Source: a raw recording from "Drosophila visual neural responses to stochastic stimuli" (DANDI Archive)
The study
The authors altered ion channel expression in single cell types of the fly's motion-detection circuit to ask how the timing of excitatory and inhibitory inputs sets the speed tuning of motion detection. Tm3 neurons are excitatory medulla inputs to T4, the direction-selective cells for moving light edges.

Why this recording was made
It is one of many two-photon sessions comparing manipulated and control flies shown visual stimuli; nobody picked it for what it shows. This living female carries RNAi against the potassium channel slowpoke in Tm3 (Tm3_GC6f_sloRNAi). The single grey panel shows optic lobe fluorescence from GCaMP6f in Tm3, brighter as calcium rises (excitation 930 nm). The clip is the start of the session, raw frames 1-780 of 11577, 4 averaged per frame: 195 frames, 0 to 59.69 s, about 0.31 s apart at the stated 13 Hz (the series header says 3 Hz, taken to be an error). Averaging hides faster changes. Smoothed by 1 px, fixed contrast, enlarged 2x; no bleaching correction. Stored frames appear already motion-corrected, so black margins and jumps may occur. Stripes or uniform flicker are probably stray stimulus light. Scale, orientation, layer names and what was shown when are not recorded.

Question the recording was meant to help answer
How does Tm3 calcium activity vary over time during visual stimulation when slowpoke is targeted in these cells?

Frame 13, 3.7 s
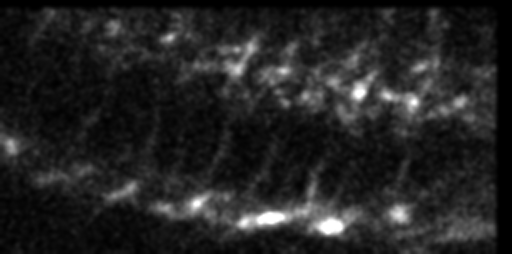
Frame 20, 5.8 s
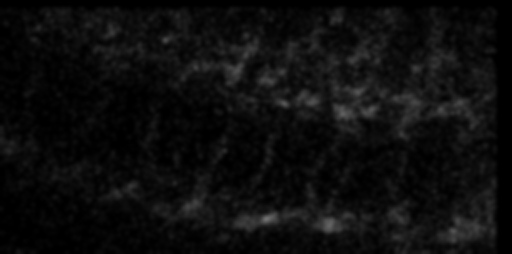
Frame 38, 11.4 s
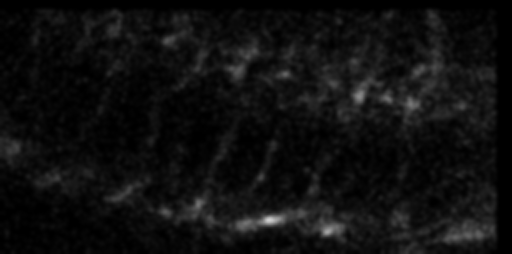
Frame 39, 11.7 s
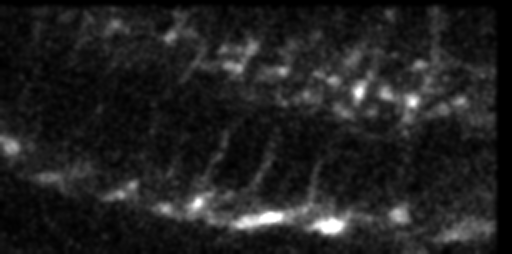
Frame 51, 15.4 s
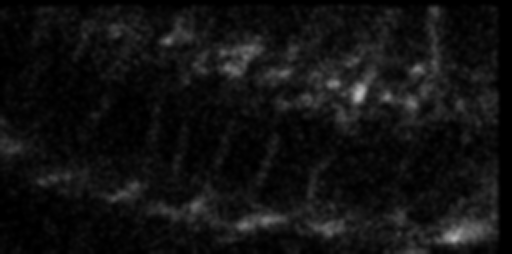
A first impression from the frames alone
Inner-edge arbors hold calcium during steady light but are only weakly engaged by the sweeps. Seen: in repeated light phases (4.9, 8.3, 13.5, 16.9, 20.3, 25.5 and 28.9 s) this row stands out after the terminals and the brightest onset arbors have faded, and it peaks about one averaged frame late. In the sweeps (40.9 and 52.6 s) the opposite holds: the arbors just outside the row are brightest, the row is modest, and by 53.2-54.5 s it shows no plateau. Established: Tm3 has several arbor levels, and band-pass Tm3 responses are reported. Inference: one cell class may carry a sustained, luminance-like calcium signal in one arbor and a transient signal at its outputs, or a passing bar may give no maintained light to sustain the row. Stimulus-locked movement that brings the row into focus during light is the main rival, along with stray light.

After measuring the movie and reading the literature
A sustained calcium layer within transient motion-circuit recordings
In one fly with a calcium sensor under a "Tm3" label, a thin row of nerve branches stayed active through all seven light flashes while most neighbouring branches and the output endings responded only briefly; whether the row is a compartment of Tm3 or another labelled cell type is untested, and the second seems somewhat more likely.

What could not be tested comes first. No single-cell label, structural channel, driver record or control with the same flashes was available, so the row's cell identity and the cause of its plateau are untested.

What is seen: one fly, seven flashes of about 2 s, one every 4 s, timed from stray light in cell-free tissue. The output endings and selected outer branches respond at onset and return to baseline. A row of patches on the inner edge of the outer band stays up until the light goes off, in 7 of 7 flashes. With the row chosen on four cycles and tested on the other three, it keeps 73-99% of its peak, against -19 to 8% for outer branches and 0-4% for endings. Stray-light subtraction and shift regression leave it. Averaging four frames cannot make a plateau over a second long, although it blurs the onset lag, and one optical plane can mix cells. The split is not perfect: some outer sites are also sustained, and the brightest endings keep 13-16%.

The sweep half needs softening. The row reaches 0.72 and 0.88 of its flash peak in the two sweeps, while outer branches exceed theirs 1.7-1.9 fold. The absent plateau means little, because stray light shows no maintained step.

What is the row? Evidence for a second cell type: its unique signal also occupies thin processes and blobs above it, while shafts to the endings mainly follow the endings (0.92 against 0.64); in one control fly a similarly placed row runs against the endings in held-out data (-0.39). Evidence against: row and endings correlate 0.87 in the sweeps; the five distal spots I correlated were picked for having a plateau; some row signal appears in upper shafts; and another knockdown clip has no separate row. I put a second cell type at 55% and a Tm3 M5 compartment at 33%; Tm3 does branch there. L5 is only a candidate.

A separate row appears in 2 of 6 clips, under different, unrecorded stimuli; one clip lacks it and three are not comparable. It therefore does not require slowpoke knockdown, but the plateau itself was seen only in a knockdown fly.

The source paper could not be opened. The nearest paper, PMC6845231, images Tm3 by layer during flashes; passages read describe no such row, but its traces were not viewable. What remains possibly new is a sustained row beside transient endings in one fly. If a second cell is labelled, outer-band regions in such recordings may mix two signals.

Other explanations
1. Compartmentalised Tm3 (M5 collateral sustained, terminals transient), ~33%. For: Tm3 has wide M5 collaterals (PMC5435463); row and terminals move together in the sweeps (0.87). Against: opposite-sign signals beside driven shafts in the one control, and row-like signal in distal processes. Not excluded.
2. Stimulus-locked movement or focus, ~5%. For: no structural channel; outer-band texture changes (0.69 v 0.93). Against: sub-pixel shifts, shaft and terminal texture stable, 170 of 179 units survive shift regression, graded decay over the flash.
3. Stray light as the whole cause, ~1%. For: a real ~30-unit pedestal. Against: fairly even across the field, row keeps ~179 units after subtraction.
4. slowpoke RNAi causes the plateau, ~6%. For: the plateau was seen only in one RNAi fly. Against: a separate row occurs in a control and not in another RNAi clip. The effect on the plateau itself is untested.

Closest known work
PMC6845231 (opened), nearest: GCaMP6f in Tm3 and Mi1 at M1, M5 and M9/10 during 5 s full-field flashes, peak and plateau quantified separately; it uses R13E12-LexA for Tm3 and describes Tm3 flash responses as transient. Same: layer-resolved Tm3 flash imaging. Different: passages read report no sustained inner-edge row against transient terminals, no anticorrelation and no off-target cell; only ROIs positively correlated with the stimulus were kept. Its traces could not be viewed and may show an M5 plateau. Left as possibly new: the plateau-terminal split in one fly, and the anticorrelated row in one control.
PMC5435463 (opened): Tm3 has wide collaterals in M1 and M5; anatomy only.
PMC8967382 (opened): L1 has transient and sustained parts, but its sustained signal falls with luminance, opposite to this row.
PMC13211874 (opened): C2/C3 imaged by layer; different cells.
PMC11450186, PMC7485980, PMC6079023, all opened: related luminance, lamina or Mi1 imaging, not this effect.

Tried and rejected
Stray light and in-plane motion as sole causes. Slowness, ICA and PCA maps: the row separates in the main clip and rec_15983298, not in rec_15982498. rec_15982831, rec_15982229 and rec_15982483 lack clear flash blocks or comparable framing; band-wise differences in the last two could not be assigned to layers and are not counted. The sweeps' missing plateau was rejected as evidence of a different computation. The final literature search was refused (budget spent), so reports of layer-specific Tm3 calcium, L5 recordings or off-target label may have been missed.

